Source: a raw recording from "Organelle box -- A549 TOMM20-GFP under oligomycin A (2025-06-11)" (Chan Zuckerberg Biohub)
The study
Live, uninfected A549 human lung adenocarcinoma cells, GFP-tagged at the endogenous TOMM20, were given oligomycin A (0.5 or 5 µM), which blocks mitochondrial ATP synthase, or DMSO vehicle, 3 h or 21 h before the first frame. Each of the six conditions has one well of 9 fields, which may overlap and are not independent replicates.

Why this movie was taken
It is one field of the 5 µM, 3 h condition, part of a collection comparing dose and time with vehicle; it was not chosen for what it shows. Top left: TOMM20-GFP (mitochondrial outer membrane), a maximum projection that may not span the cells' whole depth. Top right: brightfield, one plane. Bottom left: nuclear stain. Bottom right: merge, GFP green, nuclei magenta. Spinning-disk confocal, 0.349 µm per pixel. Only 3 frames, at 3, 4 and 5 h after treatment, so there is no pre-treatment frame, and cells can move, divide or detach unseen between frames. Contrast is fixed across the movies, gamma 0.7; the brightest parts can saturate. Bleaching, drift and focus are uncorrected.

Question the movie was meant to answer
Between 3 and 5 h after 5 µM oligomycin A, do the TOMM20-GFP signal, the nuclei or the cells in brightfield change, and if so, how?

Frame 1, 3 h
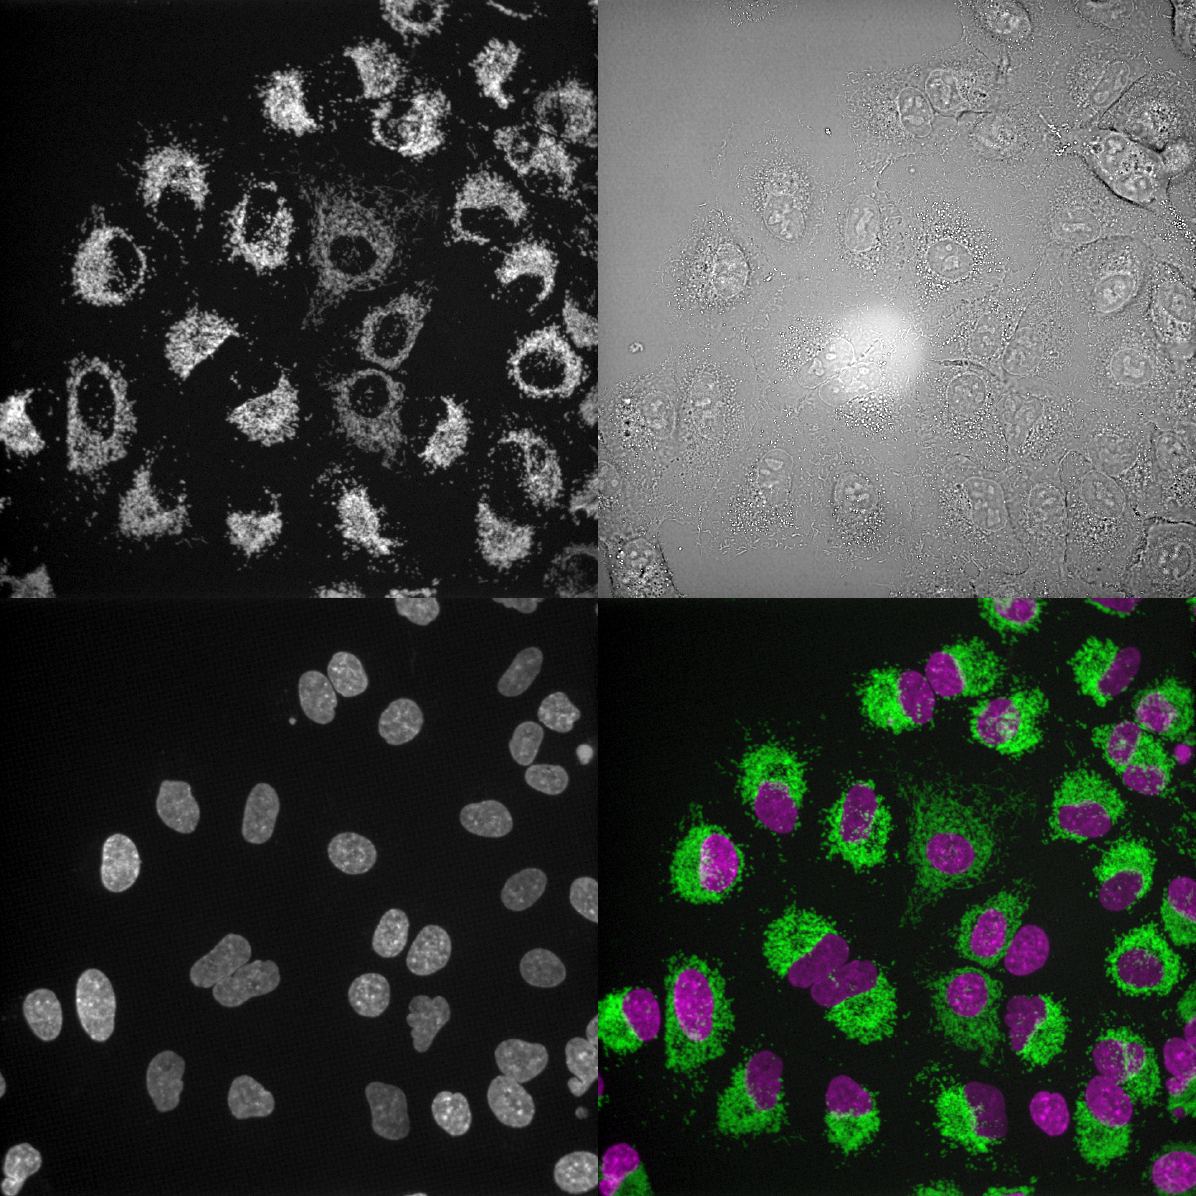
These A549 cells carry GFP on TOMM20, an import receptor of the mitochondrial outer membrane, so the signal shows where mitochondria lie and how they are shaped, not their membrane potential or ATP output. Normally protons pumped by the respiratory chain flow back through ATP synthase, driving ATP production, while fusion and fission keep remodelling the mitochondria. Oligomycin A blocks the proton channel of ATP synthase, so respiration slows and the cell must lean on glycolysis. The experiment asks how mitochondria and cells fare under that block.

At 3 h, most cells hold their mitochondria as dense, granular crescents or rings against the nucleus, with separate dots scattered outward. A vehicle field at the same time keeps longer threads, so the granular form fits fragmentation, which oligomycin causes in neuroblastoma cells [PMC7914502]. Crescents beside the nucleus also occur in a vehicle field (21 h well), so that position alone is not a drug sign, and one field per well cannot settle the cause. One central cell differs most, with a dimmer mesh and thin filaments reaching into its periphery; a few nuclei have almost no TOMM20 signal around them, so tag expression probably varies between cells.

The cells remain attached and mostly well spread, with visible nucleoli. Their nuclei are mostly smooth ovals, a few lobed, with no clear mitosis or widespread condensation, so there is no sign of mass death, plausibly because glycolysis is supplying ATP.

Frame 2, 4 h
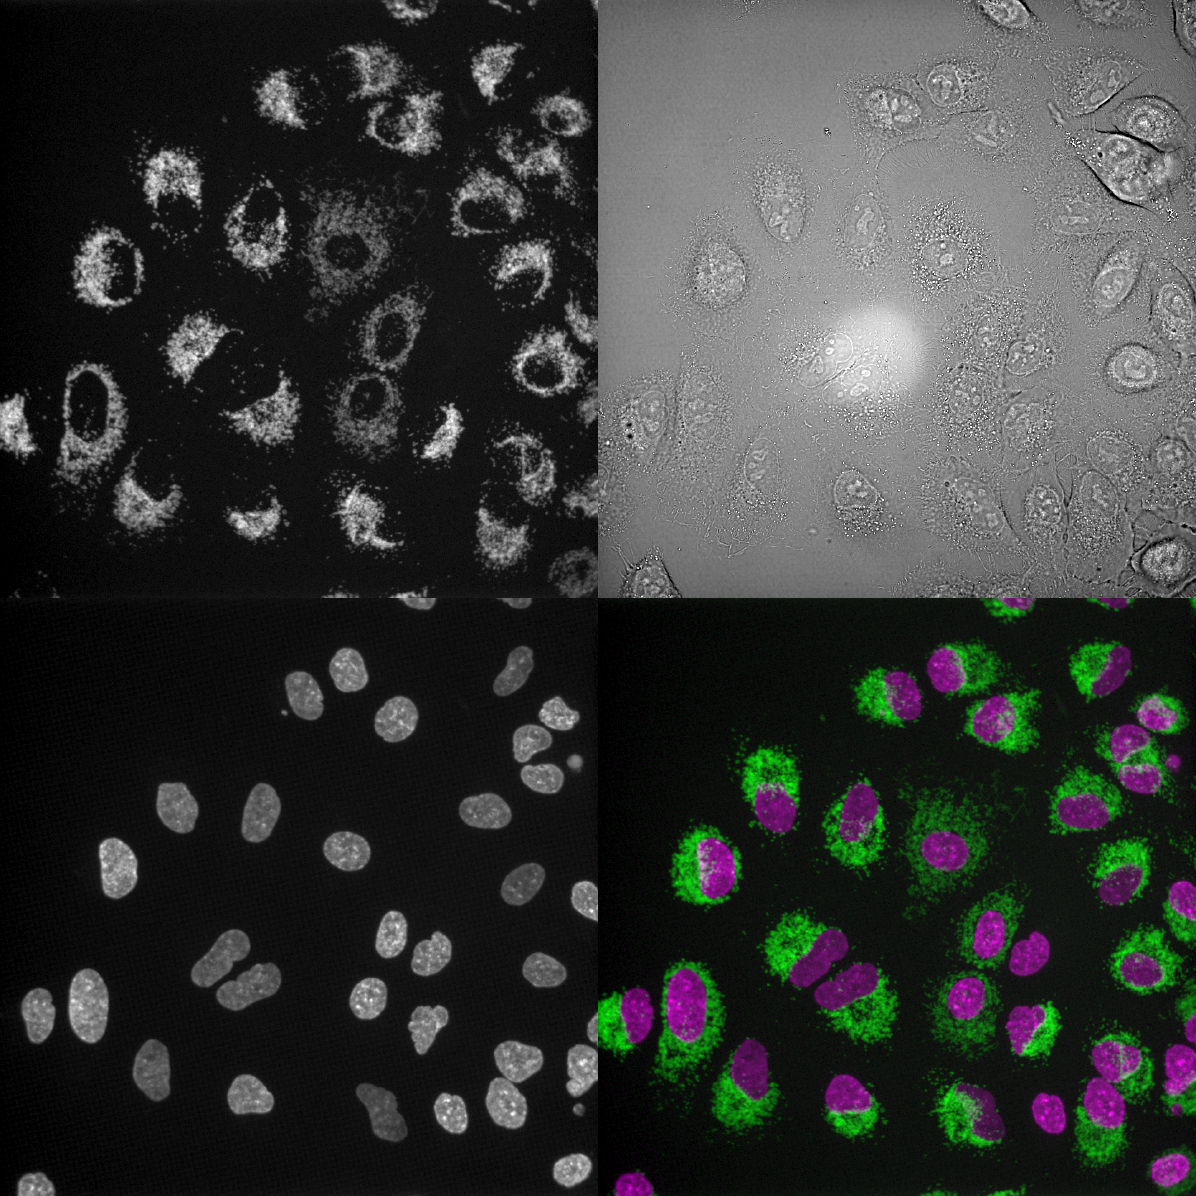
The cells are starting to tighten around their nuclei while staying attached, and the mitochondrial network changes only modestly. The central dim cell still sends thin, branched filaments into its periphery, though these are rearranged, fainter and sparser, and short pieces and dots make up more of its edge. Fission outpacing fusion could contribute: in other cells oligomycin leads AMPK to phosphorylate the fission factor Mff [PMC7658986], which recruits Drp1, and it can trigger cleavage of the fusion protein OPA1 [PMC7914502]. Neither is measured here, and threads also shorten over this hour in a vehicle field, so the shift is not specific to the drug.

Elsewhere the mitochondria remain granular and beside the nucleus, and some crescents are smaller or narrower. Total TOMM20-GFP in the field falls by about 28%, against about 14% in the vehicle field; with bleaching and focus uncorrected, that is not evidence of protein loss or mitophagy.

Nuclei begin to shrink slightly, to a median 92% of their earlier projected area (98% in vehicle). Several become notched or bent, including one with almost no TOMM20 signal around it that loses about a quarter of its area, while two touching nuclei have moved apart. Cytoskeletal forces or migration could explain this. With no clear mitosis or widespread condensation, most cells still appear to tolerate the block.

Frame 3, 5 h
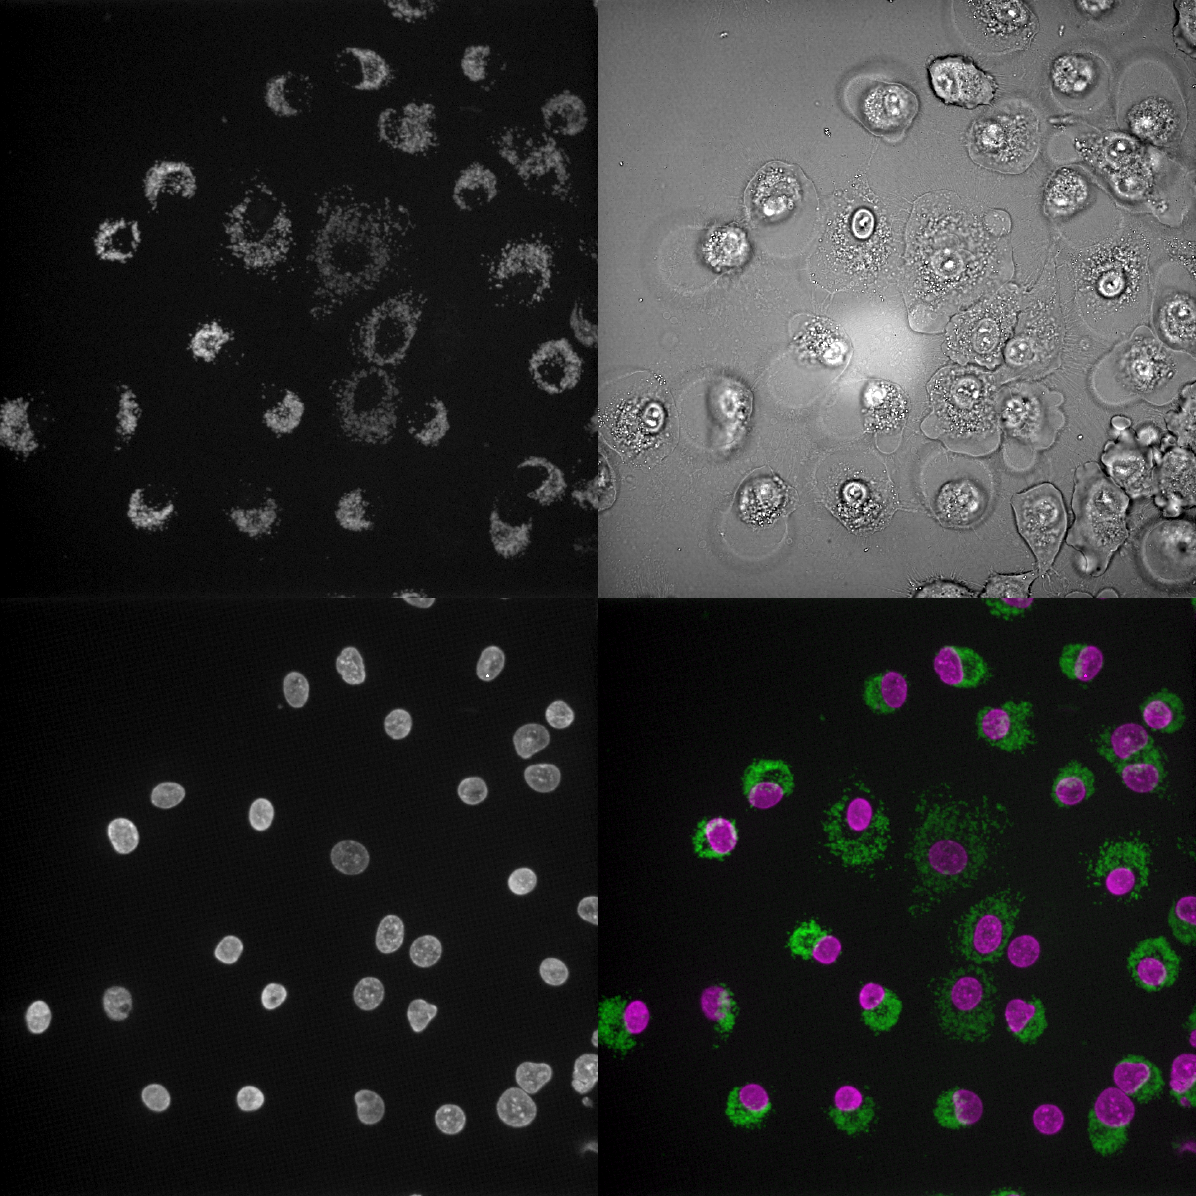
The cells are now in acute injury, and many are probably dying. Between 4 and 5 h, many flat cells contract into granular bodies around the nucleus and push out smooth, nearly clear membrane balloons, some 20 to 30 µm across. These balloons hold no visible TOMM20-GFP, so mitochondria stay in the cell body. Such ballooning fits oncotic injury: when ATP is severely depleted, water enters and the membrane detaches from a weakened cytoskeleton [PMC3513597]. ATP and membrane integrity aren't measured, and pyroptosis, late apoptosis, or osmotic stress could look similar.

Most nuclei become smaller and rounder, typically a little over half their area an hour earlier and some under half; the notched pair is now two small ovals. Vehicle nuclei keep about 96% over the same hour. Chromatin compaction and lost cytoskeletal tension probably contribute; no nucleus clearly fragments as in classic apoptosis.

Mitochondria remain punctate, in smaller, dimmer clusters, and most of the central cell's peripheral filaments are now gone. Total TOMM20-GFP falls by about 55%, against 13% in vehicle, so similar bleaching alone would not explain it; contraction, focus or protein loss may add. The central cell keeps three quarters of its nuclear area and scattered dots, yet also bulges.

A second field of this well balloons too, while a vehicle field stays mostly spread. That makes oligomycin the likely cause, but it is one well per condition, and a 5 µM field treated for 21 h shows no comparable wave of ballooning over its own two hours.

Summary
ATP synthase uses the proton gradient built by respiration to make ATP. Oligomycin A blocks it, leaving cells dependent on glycolysis, while the balance of fusion and fission shapes the mitochondria. At 3 h, most cells are spread and attached, with granular mitochondria gathered beside the nucleus; a vehicle field keeps longer threads, and one central cell here still has thin peripheral filaments. At 4 h those filaments persist but are sparser and fainter, several nuclei are notched, and nuclei have begun to shrink slightly, while cells remain spread. By 5 h, many cells have contracted and carry large, clear membrane balloons without visible mitochondria, most nuclei are smaller and rounder, and the central cell's filaments are mostly gone. This looks like acute injury, plausibly ATP shortage, failing ion pumps and weakened membrane-cortex attachment, though none was measured. Nearly all nuclei remain in place, so detachment is limited, but survival is unknown. The main change falls between 4 and 5 h, after a small earlier shift.

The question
Yes, all three change. Total TOMM20-GFP falls about 28% by 4 h and a further 55% by 5 h, against 14% and 13% in a vehicle field; many perinuclear clusters shrink, and the central cell's filaments are mostly lost by 5 h. Threads shorten in vehicle too, so that trend is not specific to the drug, and cell rounding and focus prevent reading the dimming as TOMM20 loss. Median nuclear area goes from about 190 to 172 to 92 µm² (vehicle 183 to 176 to 173). Brightfield shows spread cells at 3 and 4 h, but contraction and ballooning at 5 h, repeated in a second field of this well and not in the vehicle field. The movie answers clearly what happens to cells and nuclei, but only partly for TOMM20-GFP. The vehicle comparison favours oligomycin as the cause, but with one well per condition it cannot prove it.

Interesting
1. Nuclear shrinkage can separate from cell contraction. At 5 h, a cell beside the central one, and about three others, keep scattered mitochondria and a broad body around a much smaller nucleus. Chromatin compaction or altered nuclear water balance might act directly. Confidence: high for the separation, low for the cause. Test: measure nuclear volume in 3D with a cytosolic volume marker and actin perturbation.

2. Isolated cells lose more nuclear area than crowded ones in this field (rank correlation with neighbour number about 0.7, 26 nuclei), whereas TOMM20-GFP around the nucleus at 3 h does not predict shrinkage. Contact or a thinner, flatter starting shape might matter. Confidence: low, because a second field of the well shows no such trend with neighbours; in both fields larger nuclei shrink more. Test: relate density, starting nuclear area and injury across all nine fields.

3. Injury appears in many cells within one interval, yet a 5 µM field treated for 21 h stays mostly spread, with only some cells contracting or blebbing. A shared energy threshold alone would not predict that, unless the remaining cells had adapted; a medium, osmotic or handling effect in this well is possible. Light alone is less likely, as the vehicle field was imaged at the same intervals without ballooning, but light combined with the drug remains open. Confidence: moderate for near-synchrony, low for the cause. Test: image every few minutes with ATP and membrane-integrity reporters, replicate wells and unilluminated fields.

